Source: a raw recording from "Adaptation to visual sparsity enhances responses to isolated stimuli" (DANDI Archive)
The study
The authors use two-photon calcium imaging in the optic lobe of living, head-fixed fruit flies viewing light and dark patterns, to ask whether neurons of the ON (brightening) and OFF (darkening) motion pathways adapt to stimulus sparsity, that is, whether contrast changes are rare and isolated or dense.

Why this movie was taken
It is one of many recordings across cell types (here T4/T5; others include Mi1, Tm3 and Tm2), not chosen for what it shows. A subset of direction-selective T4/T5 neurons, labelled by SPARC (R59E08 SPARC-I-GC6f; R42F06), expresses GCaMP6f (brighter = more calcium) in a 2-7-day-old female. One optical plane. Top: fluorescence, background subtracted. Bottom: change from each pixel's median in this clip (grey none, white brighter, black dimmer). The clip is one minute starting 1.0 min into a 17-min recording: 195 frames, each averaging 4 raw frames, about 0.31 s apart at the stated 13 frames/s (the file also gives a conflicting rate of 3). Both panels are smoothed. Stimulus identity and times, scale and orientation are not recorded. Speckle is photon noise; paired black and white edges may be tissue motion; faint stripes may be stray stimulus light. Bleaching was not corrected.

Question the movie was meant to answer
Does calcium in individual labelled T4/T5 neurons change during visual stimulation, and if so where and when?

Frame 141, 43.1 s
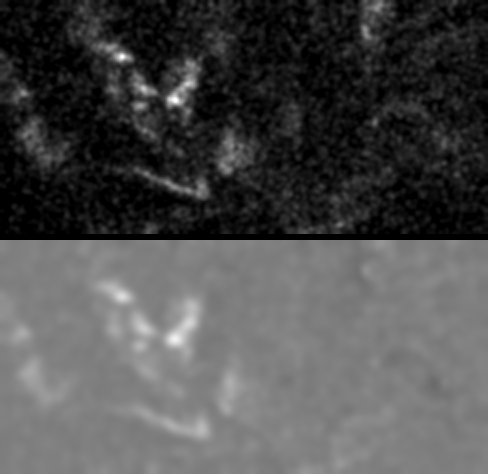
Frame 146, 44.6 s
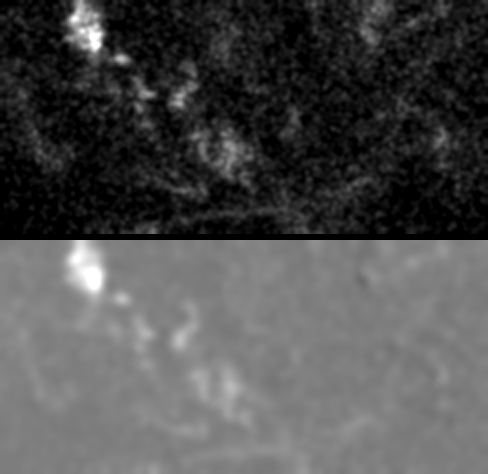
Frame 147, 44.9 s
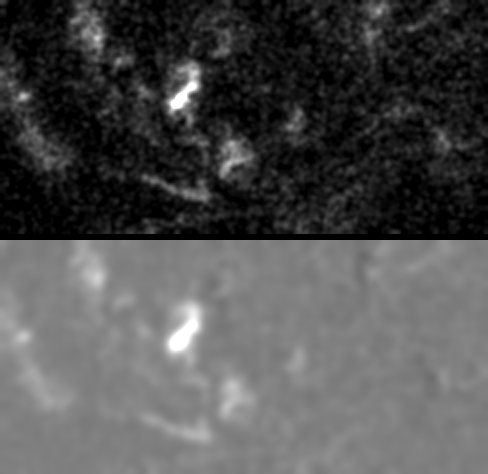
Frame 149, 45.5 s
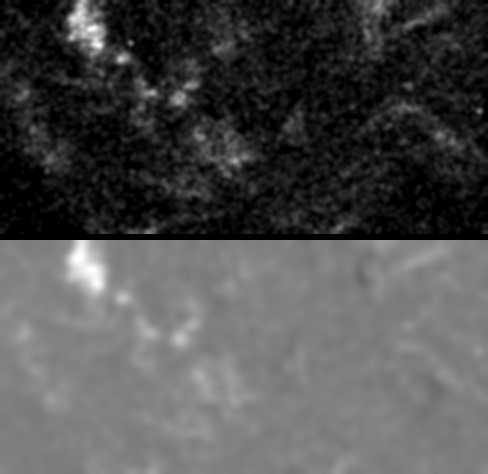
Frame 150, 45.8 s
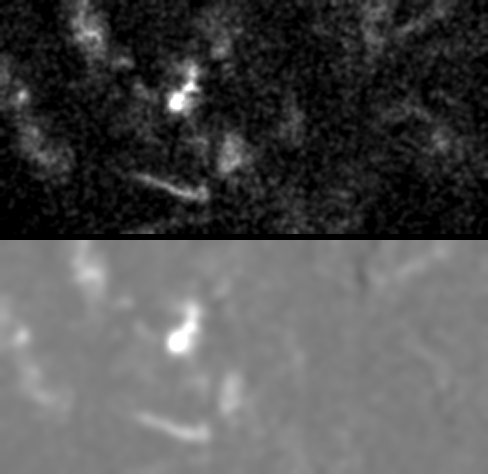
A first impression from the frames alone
Two mostly separate sets of T4/T5 processes cycle at about 1 Hz in separate bouts, each with fixed delays between cells. From 42.8 to 46.5 s, calcium passes repeatedly from the beaded process through the linking pieces to the lumpy process. From 51.4 to 55 s a different set cycles at a similar rate, neurite/compact then branched then broad, while the first set stays low. Known T4/T5 retinotopy and direction selectivity would explain this as one drifting pattern shown in two directions (inference). Each bout would then pick out cells sharing a preferred direction and give their spatial phase. With only about three frames per cycle, the rate and delays are uncertain.

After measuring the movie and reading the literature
Motion cells pulse at 1 Hz, in order
In two four-second periods in one fly, two largely different groups of motion-sensing cell branches brightened about once per second in a fixed order, and the branches that had also fired once earlier did so with similar delays, as expected if a pattern swept across neighbouring points of the fly's view.

What cannot be tested comes first. There is no stimulus log, no direction tuning for these regions, no raw-rate data and no second fly filmed at this point of the protocol, so the cause is inferred.

T4 and T5 cells each watch a small patch of the visual field and respond to motion in one direction. A striped pattern drifting past should brighten each cell once per stripe, and neighbouring cells in turn. This minute most probably shows that.

The rhythm is real. Both bouts share a best frequency of 0.99 Hz, and a scan of the whole field finds 1 Hz only then, although neurite and branch fail the test singly. In bout 1 beaded, link and lumpy peak in that order in 4 of 4 cycles. In bout 2 branch, neurite and compact do so in 4 of 4, with broad lower following compact in 3 of 4. This corrects the first reader's order. Eight of 11 regions favour one bout; blob and the two broad regions join both. 

An earlier part of the movie gives a test. At 20 s the second set fires once. In six non-overlapping regions, the times of half-rise and peak match the later phases, whichever fit window is used, and a mismatched comparison with bout 1 does not. The response centroid, however, fails to match (concentration 0.38-0.44, p at least 0.33), perhaps because cells respond for different durations. The 9.5-s event gives a smaller match with bout 1, from three regions and two distinct times. On balance this favours a moving periodic pattern and receptive-field offsets over flicker. Calcium passing along one neuron is disfavoured because link fires without beaded or lumpy, and beaded without link.

Two directions are likely but not shown. Activity changes every 4.0 s on average, and in adjoining epochs beaded or blob stay bright with little 1-Hz modulation. Something else about the stimulus, perhaps its speed, therefore probably changes too.

Could processing have made this? Averaging four frames could fold a faster rhythm to 1 Hz, but would strongly weaken it; this is unlikely, not excluded. Averaging also limits delays, which are often shorter than one 0.31-s frame. A one-minute excerpt explains why repetition in five other movies is uninformative. One optical plane prevents assigning regions to cells. Subtracting the median affects only the lower panel, and I measured the upper one.

The readable record does not describe this, and the paper was not open. The nearest paper opened, PMC8371135, measures T5 responses at the grating's frequency; PMC8769539 uses response timing to map receptive fields. Nothing biological is left as new. The observation is confirmed and its explanation ordinary; its modest use is to recover part of a missing stimulus record.

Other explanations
1. Bouts differ in speed, wavelength, contrast polarity or screen position rather than direction: about 27%, within the drifting-pattern reading. For: sustained epochs in beaded and blob. Against: event maps group with bouts.
2. Stationary 1-Hz flicker or contrast-reversing pattern: about 8%. For: common clock. Against: graded delays (0, about 0.25, 0.46 cycle in bout 1) and similar delays in one-shot events by two of three timing measures.
3. Calcium conducted along one neuron, the literal reading of 'calcium passes': about 4%. Against: link and bead respond at 10 s (z 10-15) with beaded and lumpy below 2; beaded responds at 47-50 s (z 18) with link at 0.
4. Tissue motion, focus or stray light: about 1%. Against: antiphase regions, quiet right field. The motion test itself was weak.
5. Faster rhythm folded to 1 Hz by averaging (2.25 or 4.25 Hz): about 2%. Four-frame averaging alone leaves 0.40 and 0.24 of the amplitude, an assumed 0.4-s calcium decay a further 0.17 and 0.09, while about half the mean is modulated. Not excluded without raw frames.
6. Clock wrong (3 Hz): about 2%; would make it 0.23 Hz and 17-s epochs. Round 1 Hz and 4.0 s favour 13 (inference). Order and phase matching would be unchanged.

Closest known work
NEAREST: PMC8371135 (opened, passages): imaged T5 responses to drifting sine gratings, quantified as the Fourier component at the grating frequency. Same: response follows the grating's frequency. Differs: tuning across cells, no cell-to-cell delays in the passages read.
PMC8769539 (opened, passages): maps T4/T5 receptive-field centres from response timing to eight motion directions. Same principle; differs in known stimuli and full maps.
PMC10620086 (opened, passages): 30-deg, 1-Hz gratings and 30 deg/s ON/OFF edges on T4/T5. Same candidate stimuli; another laboratory and aim.
PMC5582866 (opened, passages): T4/T5 selectivity to gratings in four directions by layer.
PMC7069908 review (opened, passages): four directions by layer, ON and OFF edges.
PMC3466426 (opened, passages): blowfly medulla; remote.
PMC5047565 (opened, word search without match). PMC6748873 unavailable.
Left as new: no new biology; only the agreement of single-event delay and periodic phase in 9 region comparisons of one fly, which follows from known retinotopy.

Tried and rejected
Link as blur of beaded and lumpy: rejected, mixture R2 0.34. Conduction in one cell: disfavoured. Shared motion or light: not supported, weak test; whole-field registration is biased by activity; one motion run crashed and was redone. Delay match by centroid: came out against; in the block-wise version it gave 0.59 for the 20-s event and 0.53 for the 10-s event, against 0.81 and 0.68 for half-rise, with phases alone giving 0.63 and 0.47, and blocks are not independent. Half-rise was the first measure computed together with the centroid, so choosing it was not blind; peak time, added later, agrees. 1-Hz scan in five other movies: none, uninformative. Hits at 0.4-0.5 Hz are isolated transients and at 1.6 Hz the sampling limit (inference). Searches ran out.

